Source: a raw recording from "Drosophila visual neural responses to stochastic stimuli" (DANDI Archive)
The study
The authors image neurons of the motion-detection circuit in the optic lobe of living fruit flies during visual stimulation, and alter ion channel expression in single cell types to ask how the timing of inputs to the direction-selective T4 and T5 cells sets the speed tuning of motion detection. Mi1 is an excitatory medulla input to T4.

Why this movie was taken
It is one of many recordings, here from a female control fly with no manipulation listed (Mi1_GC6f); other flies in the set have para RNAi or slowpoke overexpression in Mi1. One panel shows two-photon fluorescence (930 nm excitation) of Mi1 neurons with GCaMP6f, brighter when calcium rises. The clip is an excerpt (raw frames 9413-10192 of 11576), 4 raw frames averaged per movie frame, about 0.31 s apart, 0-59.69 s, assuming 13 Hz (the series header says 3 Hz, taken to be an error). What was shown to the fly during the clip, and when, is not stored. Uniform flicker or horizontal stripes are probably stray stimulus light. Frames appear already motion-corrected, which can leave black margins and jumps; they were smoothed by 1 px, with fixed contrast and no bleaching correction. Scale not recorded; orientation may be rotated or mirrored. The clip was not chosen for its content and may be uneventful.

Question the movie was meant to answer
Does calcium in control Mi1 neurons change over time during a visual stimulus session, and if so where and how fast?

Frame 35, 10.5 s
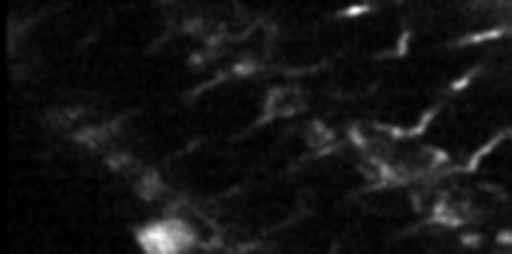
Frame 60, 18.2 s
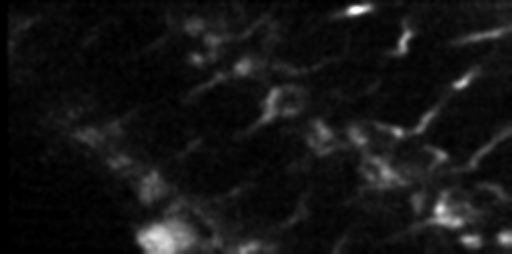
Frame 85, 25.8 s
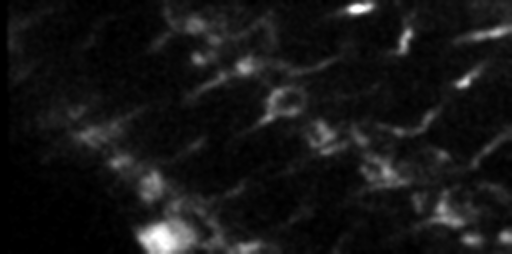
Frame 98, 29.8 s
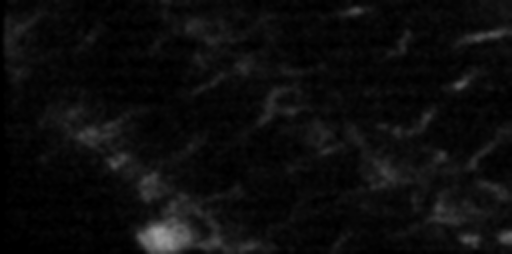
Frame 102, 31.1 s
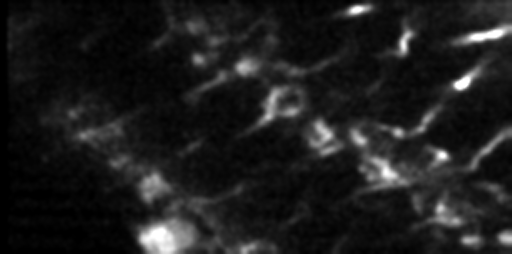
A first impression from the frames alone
The two Mi1 layers part repeatedly during calcium falls: the opposite layer holds its signal longer. Seen: in five steep falls the ring's layer loses roughly half its signal, while the opposite-layer arbors away from the mass lose little or lose it later. At 40.6-40.9 s they remain clearly visible when the ring's layer has nearly faded. The layers rise together, so they differ mainly on the way down. Established: Mi1 arborises in several medulla layers, and release onto T4 is in M10. Inference: if the opposite layer is M9/10, calcium may last longer at the output arbor than in M5, through slower removal, different channels or local input. The fluorescence timing relevant to T4 would then depend on the layer measured. The repetition makes a chance fluctuation unlikely, but a tilt that recurs with each fall is not excluded.

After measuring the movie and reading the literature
Smaller calcium swings in two branch tufts
In one fly, two of three measured Mi1 branch tufts in one layer lose less brightness after shared peaks, but they also brighten less and at least one belongs to a different column, and no slower calcium decay was established there or in four other flies.

The tests this claim needs most could not be run: both layers of one traced Mi1 cell, a structural marker, the stimulus times and the unaveraged frames. What follows is one fly, three regions in the lower-left band and six in the ring's band. The bands are probably M9/10 and M5 (inference; unlabelled).

In five of five named falls, two of the three lower-left tufts lose less than the ring and the large arbor. The third usually falls with them, and lags clearly behind in only two of five. So the layer as a whole does not hold its signal.

The two tufts also rise less, about 0.2-0.3 of their mean against 0.7-0.8, and subtracting local haze does not remove this. Judged against their own rise, they keep a larger share than the ring band in 20 of 25 events when peaks are picked in the ring band, but in only 15 and 12 of 25 when picked in their own band. The band difference in fall/rise includes zero both ways. Peak choice therefore makes part of the effect.

Does any slower decay remain? A control with an artificial delay shows that the fit would detect 0.6 s, and mostly 0.3 s, but not 0.15 s. Against its best-matched top arbor, the left tuft shows 0.12 (-0.15 to 0.38), compatible with none or 0.15 s. Several results point the other way: against the ring the tuft is late (0.42, 0.15-0.81), the third tuft slightly so (0.24, 0.09-0.50), and all five lower-left segments have lower fall/rise ratios than all eight ring-band segments. But the ring is itself quick compared with other arbors in its band, and the middle tuft goes in the opposite direction.

The comparison mixes columns. Residual correlation follows the left tuft's neurite to the top arbors, not the ring. Different visual input is likely, though untested. It is not the whole cause, because the matched top arbor still swings more.

In four readable flies the bands move together (r 0.80-0.97; lags -0.018 to 0.037 s). None is clearly slower; the para RNAi fly is borderline. Not all details agree: one control shows hysteresis of 0.24 with zero lag, and lower-left residues at two frames are somewhat high in the slowpoke fly (0.31-0.51, few peaks).

Averaging to 0.31 s could hide a short delay, and a one-minute excerpt limits events; neither would create smaller swings. Overlapping cells or axial tilt could. Region-dependent calcium in medulla neurons is already in print (PMC8396179). I conclude smaller swings in two tufts, cause untested.

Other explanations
1. Slower decay at M9/10 arbors (first reader): about 15% for oppA, under 5% for the layer. For: the five 'against' items above. Against: oppB goes the other way (late fractions -0.33 to -0.61), oppC to best matches is near zero (-0.06 to 0.15, except ring 0.24), layer difference interval includes zero, no clear repeat.
2. Lower gain or higher resting signal in oppA/oppB: contributor, about 40%. For: smaller rise and fall after surround subtraction. Against: no general layer difference; CV is higher in the opposite layer in rec_15982403, similar in rec_15982603 and at least as high in most segments of rec_15982362.
3. Different columns, different stimulus: contributor, about 60%. For: seed maps. Against: topM-oppA difference remains. No cell was traced.
4. Peak choice in the ring layer: contributor, about 50%; my first estimate of 'minor' was too low. The raw percentage order survives it.
5. Tilt or focus: about 10%. In-plane mean shifts at peaks under 0.3 and 2 frames later under 0.15 display px, but single frames shift to 2.5 px and axial motion is untestable.
6. Stray light or saturation: under 3% (background SD 1.3% of tissue; saturated pixels 0.03%). Bleaching was not measured separately; it cannot make second-scale falls (inference).

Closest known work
PMC8396179 (opened at passages), nearest: a review stating that in medulla intrinsic and transmedullary neurons, measured with GCaMP6f and ASAP2f, voltage decays from the input site while calcium dynamics are compartmentalised and differ between regions. Same: region-dependent calcium in this neuron class. Differs: voltage measured too; the passage gives no Mi1 fall times. The primary study (recalled as Yang et al. 2016, PMC5606228) could not be opened, a lead only.
PMC13211874 (opened at passages): Mi1 axon-terminal GCaMP6f flash responses and filters; no Mi1 layer comparison in those passages.
PMC6079023 (opened at passages): Mi1 calcium in layers 8-10 with other indicators; no layer comparison seen.
PMC7655108 (opened at passages): Mi1 dendrites in M1 and M5; anatomy only.
Left as new: nothing established; a possible small lag in one tuft.

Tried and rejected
Unnormalised late weights, which favour high-gain targets, replaced by gain-normalised fractions; I withdraw the claim from them that oppA has no more delay than same-layer pairs: against the ring it has slightly more. Hysteresis: inconsistent (big->oppB -0.69; ring->oppA 0.19; rec_15982603 0.24), affected by regression noise. One-frame fall/rise for oppB (interval -24 to 24) is useless. Fall/rise ratios in other movies are unstable on plateaus. Best-pair matching favours similarity.

